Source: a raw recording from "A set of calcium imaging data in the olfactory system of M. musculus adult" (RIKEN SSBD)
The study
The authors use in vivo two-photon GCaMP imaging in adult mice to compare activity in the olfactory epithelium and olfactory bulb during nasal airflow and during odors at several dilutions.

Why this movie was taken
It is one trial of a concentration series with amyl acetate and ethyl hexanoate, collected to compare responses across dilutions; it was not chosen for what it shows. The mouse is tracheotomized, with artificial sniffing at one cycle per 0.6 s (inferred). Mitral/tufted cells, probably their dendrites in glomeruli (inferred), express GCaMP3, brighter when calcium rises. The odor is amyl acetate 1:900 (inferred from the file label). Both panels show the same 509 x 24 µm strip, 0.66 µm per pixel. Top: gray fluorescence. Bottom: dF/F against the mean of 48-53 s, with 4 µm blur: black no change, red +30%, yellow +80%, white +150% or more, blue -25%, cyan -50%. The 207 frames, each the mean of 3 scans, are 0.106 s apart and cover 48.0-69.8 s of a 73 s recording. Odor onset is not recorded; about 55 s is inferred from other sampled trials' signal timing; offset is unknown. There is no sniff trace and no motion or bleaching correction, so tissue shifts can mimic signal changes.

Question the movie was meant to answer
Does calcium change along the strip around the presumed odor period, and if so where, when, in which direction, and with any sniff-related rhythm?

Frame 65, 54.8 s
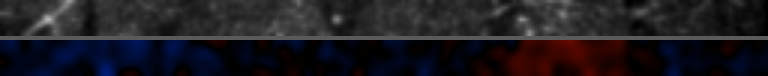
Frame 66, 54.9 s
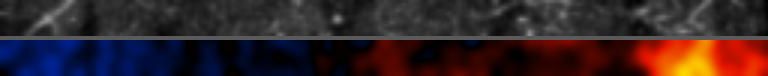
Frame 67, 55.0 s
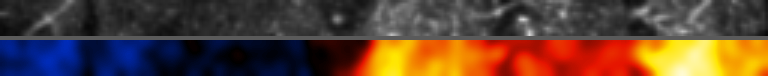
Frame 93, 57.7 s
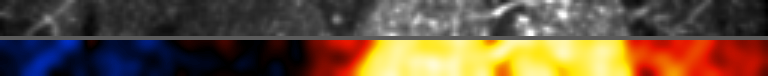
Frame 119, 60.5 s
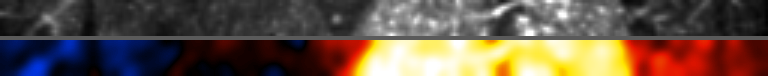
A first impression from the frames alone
Odor peaks may sit about half a sniff from airflow peaks, so the paired-spot glomerulus may keep an odor phase while its neighbours return to the airflow phase. Seen, from peak times in the notes: pre-odor pulses put the end stretch's peak near 54.5 s, and its late pulses at 62.9 to 69.5 s fit that same 0.6 s clock. The first strong odor peak is at 55.4-55.5 s, about half a cycle off the clock. Paired-spot peaks at 61.4, 62.0, 62.6, 63.2, 63.8 and 64.4 s fall almost exactly on 55.4-55.5 s plus multiples of 0.6 s. One complication is that peaks near 60.4-60.5 s have slipped about 0.15-0.25 s later than that odor clock. Inference: odor-evoked and airflow-evoked excitation may use different parts of the nasal cycle. The paired-spot glomerulus would then be the one still reading odor, and the others would be back on airflow. This recasts the reported phase switch. Frame time is 0.106 s, and slow GCaMP3 rise during strong responses could delay peaks.

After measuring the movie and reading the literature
One glomerulus flips sniff timing after odor ends
During amyl acetate no glomerulus pulsed half a sniff away from the airflow timing, but after the odor, in the two trials with the most concentrated odor (one mouse), the paired-spot glomerulus pulsed about half a sniff off both its resting timing and its own odor timing, so it was not holding an odor phase.

Mitral/tufted glomeruli in this strip pulse with each artificial sniff. The first reader proposed that odor moves the pulses half a sniff away from airflow, and that the paired-spot glomerulus keeps this odor phase while others return to airflow. The decisive tests, a pump trace and the full-rate recording, could not be run. I used calcium in undriven regions as the clock; its period is 0.599 s and its phase is the same before and after odor.

The odor half of the claim fails. Of 136 odor peaks in four glomerular regions and four amyl acetate trials, none is 3/8 of a cycle or more from the clock. Fitted shifts are 28-84 ms here and at most 101 ms elsewhere, where half a sniff is 300 ms; an injected half-cycle shift is recovered. The reader's 55.4-55.5 s anchor is the summit of the end stretch's first rise, not a steady sniff peak.

The late half is real but means the opposite. Six of six paired-spot peaks between 61.3 and 64.6 s are about half a cycle off the clock, and 281-297 ms off that glomerulus's own odor phase. It keeps neither phase. Odd and even frames, trend order, eight sub-bins, display gamma and linear deconvolution all agree, and tissue shifts are a fraction of a pixel. The three-scan averaging delays all regions equally and cannot make one flip.

The flip occurs in two of four amyl acetate trials: here and at 1:100, where 14 of 14 later peaks show it until the movie ends. At 1:2700 and 1:8100 the glomerulus falls below baseline with almost no rhythm. The neighbour's late pulses are weakly off clock in three trials and unclear at 1:100. All come from one mouse, one trial per dose.

The cause is untested. Tonic after-excitation cut by airflow-locked inhibition is my leading guess (about 35%), but three results go against it: the end stretch, and the neighbour after ethyl hexanoate, are raised yet in phase; folded waveforms lack sharp troughs; and at 1:100 the phase slides smoothly, starting before presumed odor end. Residual odor on reverse flow and a latency or cell-type change remain open.

The nearest paper I opened, PMC7378796, reports two sniff-phase groups and odor phase advance. What is left is one glomerulus inverting its phase after odor. The probable source, Iwata et al. 2017, could not be opened and may already show it.

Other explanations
1. First reader: odor phase is half a cycle from airflow and E keeps it. Under 3%; 0 of 136 odor peaks, and E's odor and late phases are opposite.
2. Onset summit read as a sniff peak. About 95% as the source of the reader's anchor; it cannot explain E's late phase. A linear indicator lag is constant at one frequency, and deconvolution (assumed tau 0.4 s) keeps the flip (-165 to about +170 ms); nonlinear kinetics were not tested.
3. Residual odor reaching E on reverse airflow. About 25%; fits persistence at 1:100; against: odor-responsive F/G stay in phase, and D is antiphase also at low dose. No flow trace.
4. Change of latency or of dominant cell type after strong drive. About 25%; fits the smooth slide in 1:100; cell identity unknown.
5. Motion. About 3%; sniff-locked shifts 0.02-0.16 display px, bright and dim parts of E agree, edge at the glomerular border.
6. Pump timing change. About 2%; other regions keep their phase at the same time.
7. Image processing. About 2%; three-scan averaging to 0.106 s gives 5.7 frames per cycle and delays all regions alike; odd/even frames, trend order and gamma leave the result unchanged, no repeated frames.

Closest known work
PMC7378796 (passages opened), nearest opened: mitral and tufted cells lock to different parts of the sniff, and mitral cells phase-advance with excitatory odors. Same: two phase groups and an advance with odor. Left as new: the same glomerulus changing group after odor, in 2 of 4 trials.
PMC5179112 (passages opened): respiration-mediated inhibition gates sensory responses to periods outside phasic respiratory firing. Same: the proposed mechanism. Differs: optogenetic input, single units, no post-odor flip in passages read.
PMC13066794 (opened by keyword; abstract): inverted OFF ensembles persist after odor. Differs: inversion of the ensemble response; the keywords returned no sniff-phase analysis.
PMC3610170 (passages opened): M/T glomerular calcium follows sniffs; no antiphase after-response in passages read.
PMC3626767 and PMC4208450 (abstracts only): retronasal input, relevant to rival 3.
Iwata et al. 2017: probable source, not openable.

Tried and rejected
Against my own reading: raised fluorescence does not predict antiphase in F/G or in D after ethyl hexanoate; no sharp troughs; smooth slide before odor end in 1:100; D in 1:100 is unclear (5 of 11) and D before 64.6 s is mostly not above off-frequency noise.
Rejected: half-cycle odor shift in D-G; pump change; linear GCaMP lag; motion; gamma, saturation, repeated frames; frame subset, trend order, a few pixels driving E. 
Checks crashed partway and were completed; a check's output was cut and completed in a check. 
Not runnable: pump trace, full-rate data, repeat trials per dose, cell identity, inhibition block.

